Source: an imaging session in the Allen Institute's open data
# Inhibitory cells in visual cortex register a picture that the mouse ignores

A mouse in training had one rule to follow: lick when the picture changes. For half an hour it did well with six of its eight pictures, catching 75 of 93 changes to them. With another picture it failed every time. That picture arrived 15 times in the same half hour, and the mouse never licked in time and seldom even stopped running.

The inhibitory neurons of its primary visual cortex responded to that picture almost as strongly as to the others. Their activity identified it on all 15 arrivals and marked 12 of them as changes. The information was in the cortex, and the animal did not act on it.

The same cells were strongly governed by what the body was doing. Running tripled their response to a repeated picture, and stopping to drink quietened four-fifths of them. Because this mouse ran, braked and drank on most successful trials, the brief burst of activity at a caught change was followed by a deep lull.

## The circuit and the experiment

Cortical interneurons release GABA and control when their excitatory neighbours can fire. From other work, parvalbumin cells inhibit cell bodies, somatostatin cells inhibit dendrites, and VIP cells mainly inhibit other interneurons. Further types, including neurogliaform cells, are common near the surface. Here all these classes could express the calcium indicator jGCaMP8s, so they were seen together but without labels. Any assignment of a cell to a class below is a guess.

The recording covers 502 interneurons in a column 400 µm wide, at eight depths from 43 to 309 µm, roughly layer 1 to the bottom of layer 2/3. Each was sampled about 11 times a second for an hour. Activity is given as fluorescence in percent of a cell's baseline, averaged over cells unless stated otherwise.

The mouse, a male of four and a half months, was head-fixed on a running disc. It was at the training stage in which natural photographs replace gratings. A picture flashed for 0.25 s every 0.75 s and repeated until another took its place. A lick 0.15–0.75 s after the change earned water, and a lick before it restarted the trial.

In the first 29 minutes, called the first half here, the mouse caught 80 of 122 changes and licked on 5 of 19 sham changes. It also licked too early on 180 of 326 trials. In the second half it rested more and caught only 22 of 139 changes. The pictures are lettered A to H, from most to least often caught in the first half.

## 1. The ignored picture reaches the interneurons

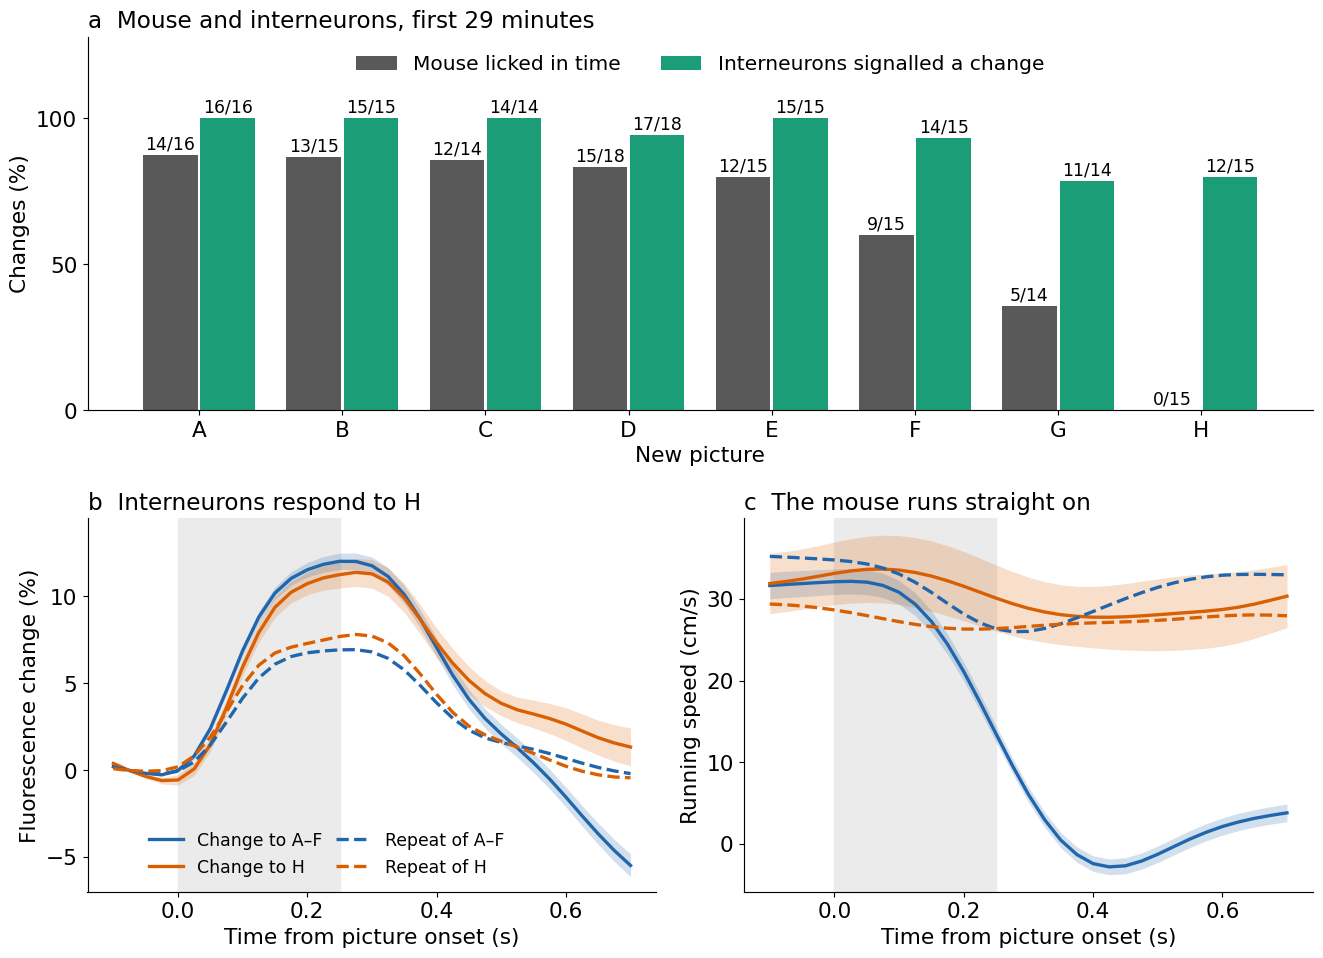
In the first half the mouse caught 60–88% of changes to pictures A to F, 5 of 14 changes to G, and none of 15 to H (panel a). In the second it caught H twice in 19 tries. When running in the first half, it braked hard for 70 of 77 changes to A–F but only 2 of 13 changes to H (panel c; grey marks the flash). Yet it caught 12 of 13 changes from H to A–F. The failure ran in one direction only, as it would if the mouse barely noticed H.

The interneurons rose by 10.5% at a change to A–F and by 9.7% at a change to H. Repeats of those pictures raised them by 6.1% and 6.9% (panel b), so the extra response to a change was about a third smaller for H. A weighted sum of the cells, tuned only on other pictures at other times and set to be fooled by 5% of each picture's repeats, detected 12 of the 15 changes to H, 11 of 14 to G and 91 of 93 to A–F.

This change signal was therefore somewhat weaker for the neglected pictures, and that may contribute. Across the eight pictures its strength tended to follow success (correlation 0.62, not significant). The overall size of the response did not follow success at all. Picture C raised the population less than H did, by 7.4%, and the mouse caught it 12 times out of 14.

The failure may lie in how other circuits use visual cortex, although this small patch sees only part of each picture. One guess is that the mouse had not yet learned the general rule and was reacting to some visual feature that G and H lack. In keeping with this, it slowed briefly even at repeated flashes, by about 12 cm/s for A–D, 4–5 cm/s for E and F, and under 3 cm/s for G and H.

## 2. The change response comes before the action and says little about it

With the mouse running, a new picture drove the population 1.7 times as strongly as a repeat of the same picture (10.7% against 6.1%). The response was reliably larger in 277 cells and smaller in 14. The difference appeared within the first tenth of a second.

The first measured sign of the mouse's decision was in its legs. On successful running trials it had halved its speed 0.23 s after the change, whereas the tongue reached the spout at 0.63 s. The interneurons thus led the braking, and the braking led the lick by 0.4 s.

During running, the size of the response did not predict the outcome. It was 10.6% for caught changes and 10.8% for missed ones. Over the whole session missed changes gave a smaller response, about 9%, because many found the mouse standing still, when a change raised the population by only 6%. On 58 occasions the mouse braked and licked at a repeated picture, and there the cells gave an ordinary repeat response (5.9%, against 6.2% without a lick). They showed no sign of having registered a change that was not there.

The detailed pattern across cells did hold some information about the outcome. After allowing for picture, speed and recent success, it predicted a catch with a correlation of about 0.3 at 0.1–0.2 s. However, it did nearly as well before the picture changed. This looks like a standing state of readiness.

The probable source of the change response is adaptation: pathways driven by the repeated picture weaken, and a new picture arrives through rested ones. The early onset fits this, as does the return to the repeat level by the next flash after a missed change.

## 3. A third of the cells climb while the screen is blank

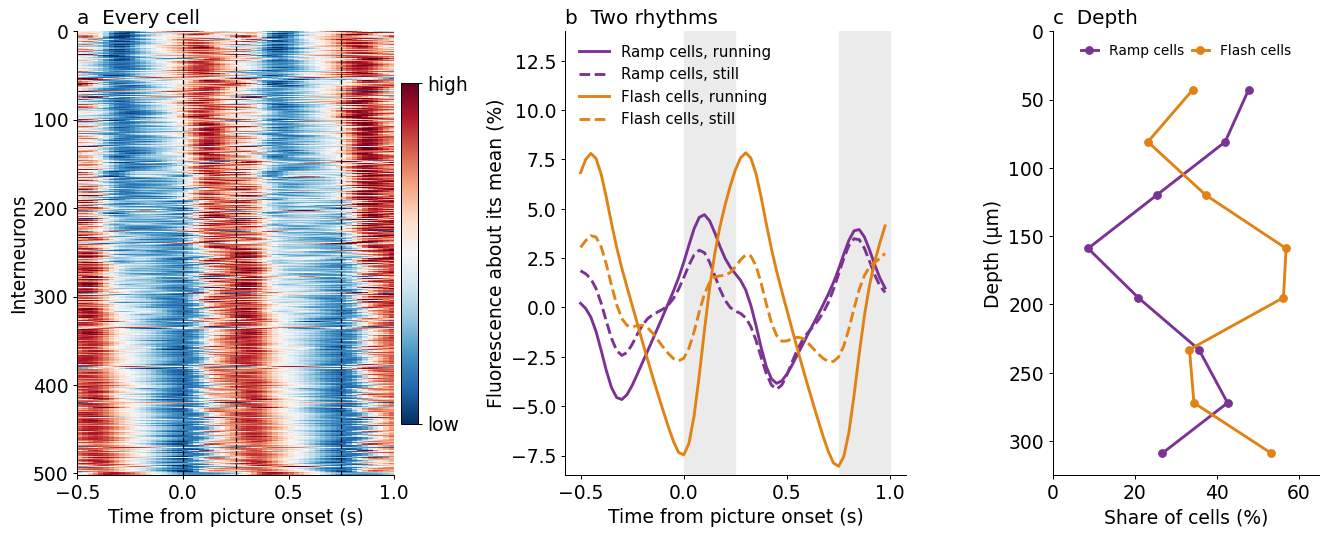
The cells were active at different phases of the flash cycle (panel a). In 201 cells (40%), called flash cells here, fluorescence rose with the picture, peaked at about 0.3 s and fell through the grey interval. In 157 cells (31%), called ramp cells, it climbed during the last quarter second of grey, peaked about 0.1 s into the next flash and then fell. The remainder lay in between, and the groups are the two ends of a continuum.

The ramp did not come from the mouse's rhythmic changes of speed. It measured 4.3% during steady running and 3–4% when the mouse stood still (panel b). Nor was it produced by correcting for the glow of surrounding tissue, since 125 of the 157 cells ramped reliably in their raw fluorescence.

In this column, with one plane at each depth, ramp cells formed two tiers (panel c). They made up 48% and 42% of the cells at 43 and 81 µm, only 9% at 159 µm, and about a third at 233 µm and 43% at 272 µm. Flash cells dominated the gap between the tiers. Ramp cells also cared less about which picture was shown: it explained a median 8% of their variation, against 19% in flash cells.

In well-trained mice, VIP cells ramp between familiar pictures and are suppressed when the picture appears (Garrett and colleagues, eLife, 2020). Some of these ramp cells are probably VIP cells, although their abundance in layer 1 and their two tiers suggest more than one type. Here the rhythm is present before the task has been mastered. It need not mean anticipation, because recovery from inhibition by the preceding flash would look the same.

One tentative link leads back to the ignored pictures. When the mouse stood still, ramp cells were more active during repeats of G and H than during the others (20% against 7%). The gap was smaller during running in the first half and not detectable during running in the second. VIP cells are known to favour low contrast (Millman and colleagues, eLife, 2020), so G and H may be fainter stimuli to a mouse. That is a guess: Garrett and colleagues describe these photographs as matched in brightness and overall contrast, so any faintness would have to lie in particular regions or scales of detail.

## 4. Movement recruits the interneurons, most of all after rest

When the mouse began moving after at least three seconds of stillness, 433 cells became more active and only 4 less. Over 43 such starts, nearly all in the second half, the population began to rise 0.2–0.3 s before the disc clearly turned and had gained 22 percentage points a second after the start. The disc trembled faintly during that lead, so the early rise may accompany a shift of posture.

Movement also amplified vision. Within the second half, a repeated flash raised the population by 1.9% in the still mouse and 5.8% in the running mouse, and 90% of cells responded more during running. Mean activity grew with speed up to about 20–30 cm/s and then levelled off.

Unexpectedly, the same speed did not always produce the same activity. Running at 20–30 cm/s held the population at 26% above baseline in the first half and 38% in the second, while the resting level stayed at 11%. Minute by minute, activity during running followed how much of the previous two minutes the mouse had spent resting (correlation 0.79, or 0.67 after allowing for time). Within the second half alone it was 30% after sustained running and 45% after long rests. Rest explained about a third of the gap between the halves, and the remainder was an unexplained rise late in the session. Recent rewards added nothing, and the raw fluorescence showed the same pattern.

Locomotion is known to recruit VIP, somatostatin and parvalbumin cells together during visual stimulation (Pakan and colleagues, eLife, 2016). Since some of these inhibit one another, their excitatory neighbours need not be more inhibited as a result. The dependence on rest suggests that the drive to the interneurons fades during a long run and recovers in pauses. Arousal signals such as acetylcholine or noradrenaline are plausible carriers, but neither they nor the pupil were measured here.

## 5. Stopping to drink quietens most of the inhibitory network

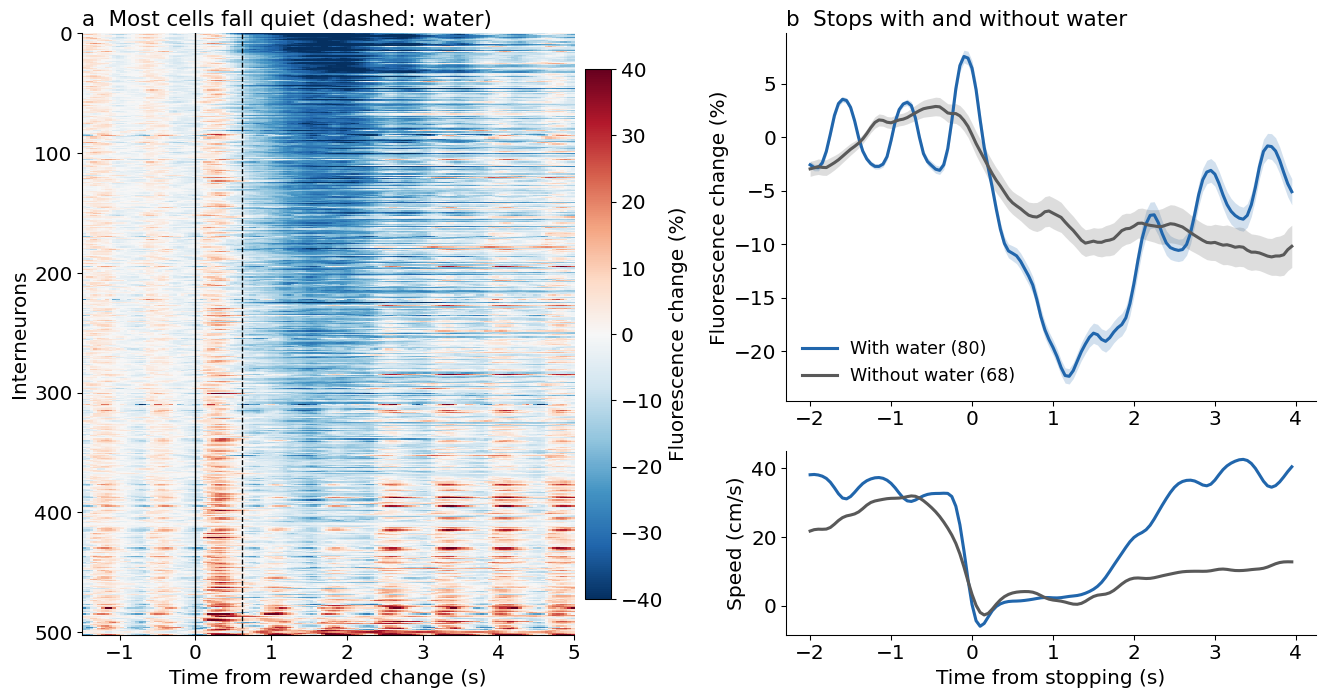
After a caught change, 408 cells (81%) fell reliably below their previous level and only 12 rose (panel a). The population dropped from 28% above baseline to a trough of 7% at 1.5 s and recovered by about 5 s. Averaged over a flash cycle, the bottom of the lull was close to the level of quiet rest. The fall occurred on 93 of 102 caught changes.

Stopping accounts for a good part of this. The decline began with the braking, before the water came, and the cells' usual relation to running predicted roughly half of it. The nine catches made from a near standstill brought no fall on average.

Even so, 80 stops with water lowered activity by 17.5 points, whereas 68 stops without water, which began more gradually and ended more slowly, lowered it by 7.9 (panel b). Fourteen of those stops included dry licking, and they lowered it by only 6.6. But dry stops in which the disc came almost fully to rest lowered it by 13–15 points, and rewarded stops involved far more licks, so the extra fall cannot be assigned to the water itself.

The lull was selective, which argues against a simple optical dimming. Ramp cells, which started higher, lost 22 points and flash cells 8. The 57 cells most sensitive to picture identity lost only 3, partly because the new picture was driving them: after missed changes during running they gained 6. The population's responses still identified the picture on 83% of flashes during drinking.

This differs from what one might expect. In mice learning an auditory task, reward activated most VIP cells across the cortex, including, more slowly, those of visual cortex (Szadai and colleagues, eLife, 2022). Here 147 of the 157 ramp cells, the best candidates for VIP cells, fell, and as a group they stayed below their earlier level for about five seconds. A plausible reading is that this mouse was already highly aroused by running, so that pausing to drink withdrew more drive than the reward supplied.

## 6. A few dozen interneurons identify a repeated picture

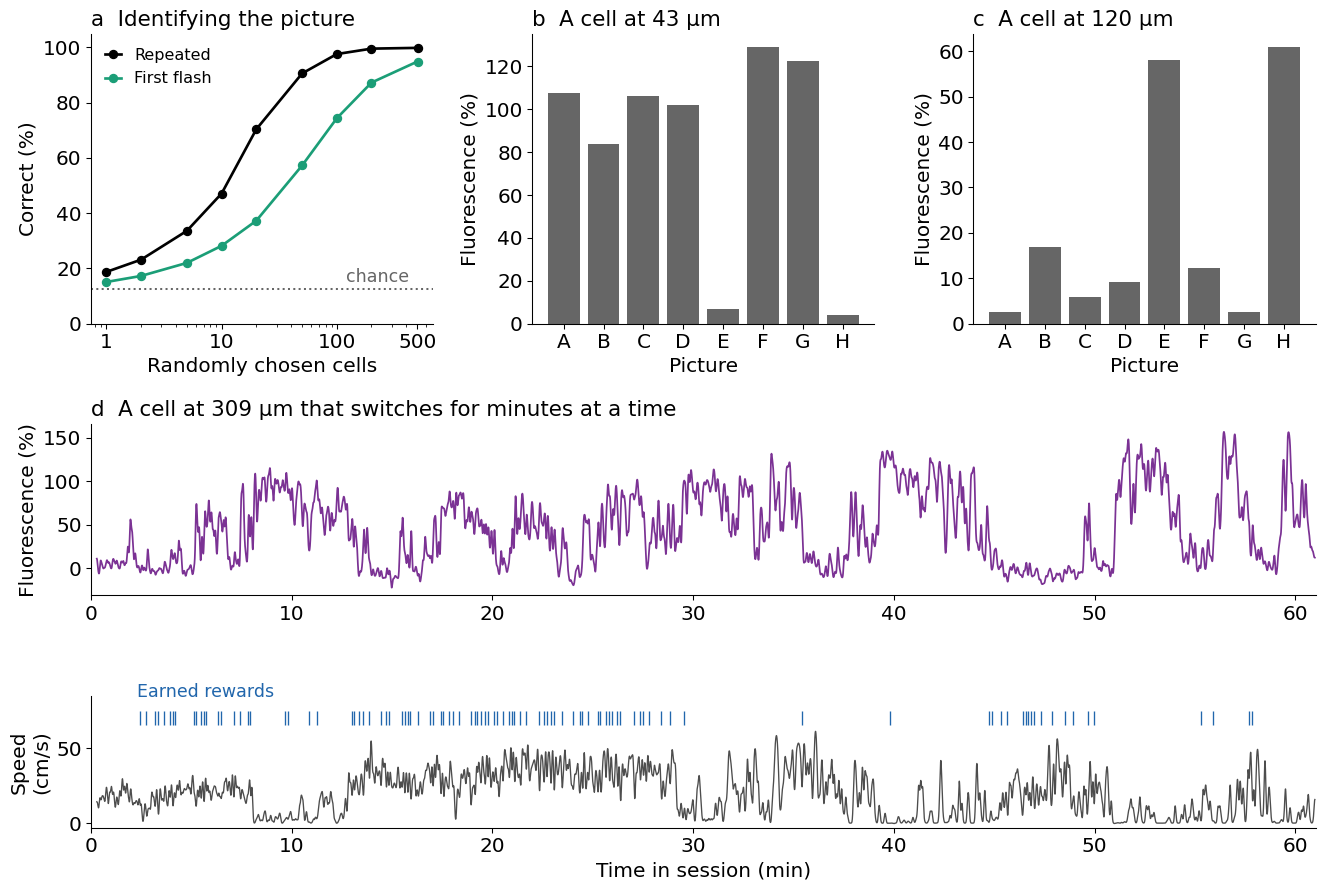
Although movement swayed them together, the cells differed greatly in their preferred pictures. Activity depended on the picture in 475 of them (95%). For the median cell the dependence was modest, 12% of its flash-to-flash variation, but in 13 cells it exceeded half.

On held-out stretches of the session, 10 random cells identified a repeated picture 47% of the time, 20 cells 70%, and 50 cells 91%, where chance is 12.5% (panel a). The ten most selective cells reached 89%, and the whole population 99.8%. The same cells also tracked behaviour: 50 cells accounted for 56% of the variation in running speed, and all of them for 80%.

The scores for repeated pictures benefit from calcium that accumulates over several flashes. After a change, the old picture's pattern faded smoothly with a time constant of roughly 1.5 s and all but vanished at once from the estimated firing. It is probably lingering calcium and should not be read as memory. The response to a single first flash is the stricter test. There, 50 cells scored 57%, 100 cells 74% and all cells 95%, with missed changes identified as accurately as caught ones (96% and 93%).

Interneurons probably inherit these preferences from the excitatory cells that feed them. If each samples a different set of partners, inhibition will carry a distinct pattern for every scene even when single cells are broadly tuned.

## 7. A few cells stand apart

Two cells were near mirror images. One, at 43 µm in layer 1, stood 84–129% above baseline for six pictures and at only 4–7% for E and H (panel b). The other, at 120 µm, reached about 60% for E and H and no more than 17% for the rest (panel c). It was the most picture-dependent cell recorded, with the picture explaining 73% of its variation. Both kept their preferences across the two halves. They lay about 400 µm apart and, for a given picture, fluctuated independently on average (correlation 0.01). They probably receive different inputs, and there was no sign that one inhibited the other.

During running, E and H were also among the most similar pairs of pictures for the population as a whole. Yet the mouse caught E on 12 of 15 occasions and H on none. For this pair at least, resemblance in one patch of cortex did not bring the same behaviour.

A cell at 309 µm followed a much slower clock (panel d). It stayed active or nearly silent for up to five minutes at a time, while the surrounding tissue did not follow. It tended to be active when the mouse ran less and earned less. The mouse caught 51% of changes when this cell was quiet and 28% when it was active, although so few long episodes could agree by chance. It was also one of the 12 cells that rose during drinking, five of which lay in this deepest plane. Some molecular subtypes of interneuron are known to prefer rest to arousal (Bugeon and colleagues, Nature, 2022), and these cells may belong to them.

## What this session suggests

In this one mouse, the inhibitory cells of visual cortex carried a fast, detailed report of the picture and of whether it had just changed. That report rode on a large shared signal set by running, rest and drinking. It was present on trials the mouse missed and for a picture it almost never answered. Performance therefore seems to have been limited less by the report than by its use, whether because the rule was not fully learned or, later in the hour, because motivation waned. Excitatory cells were not recorded, so it remains possible that the signal they sent onward was poorer than the one their inhibitory neighbours received.

